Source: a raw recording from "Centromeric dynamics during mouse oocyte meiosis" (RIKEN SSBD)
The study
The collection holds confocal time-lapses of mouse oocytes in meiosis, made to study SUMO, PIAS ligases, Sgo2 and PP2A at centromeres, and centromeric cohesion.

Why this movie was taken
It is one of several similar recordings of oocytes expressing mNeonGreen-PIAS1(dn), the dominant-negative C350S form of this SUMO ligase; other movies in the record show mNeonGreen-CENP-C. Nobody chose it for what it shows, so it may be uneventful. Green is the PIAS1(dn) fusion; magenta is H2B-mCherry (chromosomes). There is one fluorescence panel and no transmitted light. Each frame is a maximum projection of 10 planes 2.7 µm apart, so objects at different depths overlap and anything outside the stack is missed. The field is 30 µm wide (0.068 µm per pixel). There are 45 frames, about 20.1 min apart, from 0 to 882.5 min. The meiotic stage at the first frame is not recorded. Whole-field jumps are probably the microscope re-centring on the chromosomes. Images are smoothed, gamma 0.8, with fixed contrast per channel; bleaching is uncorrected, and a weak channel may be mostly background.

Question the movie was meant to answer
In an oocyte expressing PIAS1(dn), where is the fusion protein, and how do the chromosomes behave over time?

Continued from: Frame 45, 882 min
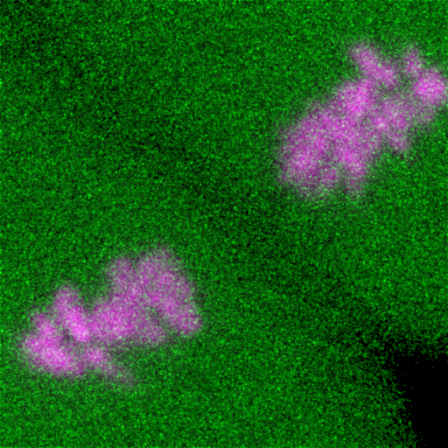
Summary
A mouse oocyte carried its chromosomes from prophase I arrest to a probable metaphase II arrest. At 0 min the nucleus was intact, with chromatin around the nucleolus. By 20 min the envelope had broken down and compact bivalents had formed, as Cdk1 normally drives. Until about 201 min the bivalents moved individually over a roughly spherical surface, probably an unlabelled microtubule ball. Many then stretched along a shared axis and drew together along it by 281 min, but this partial congression came undone as the axis rocked, faded and returned. They formed a ragged plate by 421 min, implying balanced pulling on homologues joined by chiasmata. Homologues began separating by 461 min, probably after separase cleaved arm cohesin; by 481 min two sets lay more than 20 µm apart and the cell edge had indented between them. Chromosomes stayed condensed, with no sign of a nucleus re-forming. The tracked set dispersed, regrouped and formed a plate by 742 min that held to 882 min. This suggests that most sisters stayed joined, as Sgo2-PP2A protection of centromeric cohesin would ensure.

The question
The movie answers this partly. PIAS1(dn) was concentrated in the nucleus before breakdown (0 min), and weaker over the nucleolus. At 20 min it was near background, probably diluted into cytoplasm. A cytoplasmic haze then rose throughout, to about ten times its 20 min level, without visible enrichment on chromosomes; CENP-C foci are obvious in similar recordings, but a weak centromeric pool could still be hidden. Chromosomes condensed, individualised, congressed and separated their homologues (20-481 min), then formed a second plate (742-882 min). So expression did not block meiosis I here. Two of three other PIAS1(dn) oocytes also divided, while one was still in meiosis I at the end; of two CENP-C oocytes, one divided and one had not by 822 min. These few cells show no clear effect. Cohesion and segregation accuracy remain open: overlap prevents chromosome counts, centromeres are unlabelled, and nothing proves that endogenous PIAS1 was inhibited.

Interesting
1. Both meiosis I products hold plate-like chromosome groups in broad, similarly bright cytoplasm at 882 min. The spindle lay parallel to the cell edge before anaphase, and the furrow ran in midway between the sets. In other mouse oocytes this geometry, without protrusion, gives two nearly equal cells (PMC6168559). The groups and the cleft are clear; the cell sizes and complete separation are not. Membrane and tubulin labels in full-volume imaging, with controls, would test this.

2. The bivalents' shared axis rocked back and forth, then swung by roughly 90-100° as the plate formed. The spindle may be poorly anchored or its poles still maturing, or the oocyte may have rolled. The swing is fairly certain, its cause is not. Tubulin, pole and cortical markers, imaged every few minutes in 3D, would separate these.

3. The haze climbed from early prometaphase I until about 640 min and then stayed high, although bleaching should dim it. H2B on the chromosomes did not brighten alongside it, and the other PIAS1(dn) oocytes, including the undivided one, show the same climb. New synthesis from the introduced message is the likeliest source, with slower degradation possible. If so, more mutant protein is present late in meiosis than release from the nucleus alone could supply. A co-expressed inert fluorophore, uninjected oocytes and a translation or proteasome inhibitor would distinguish these.

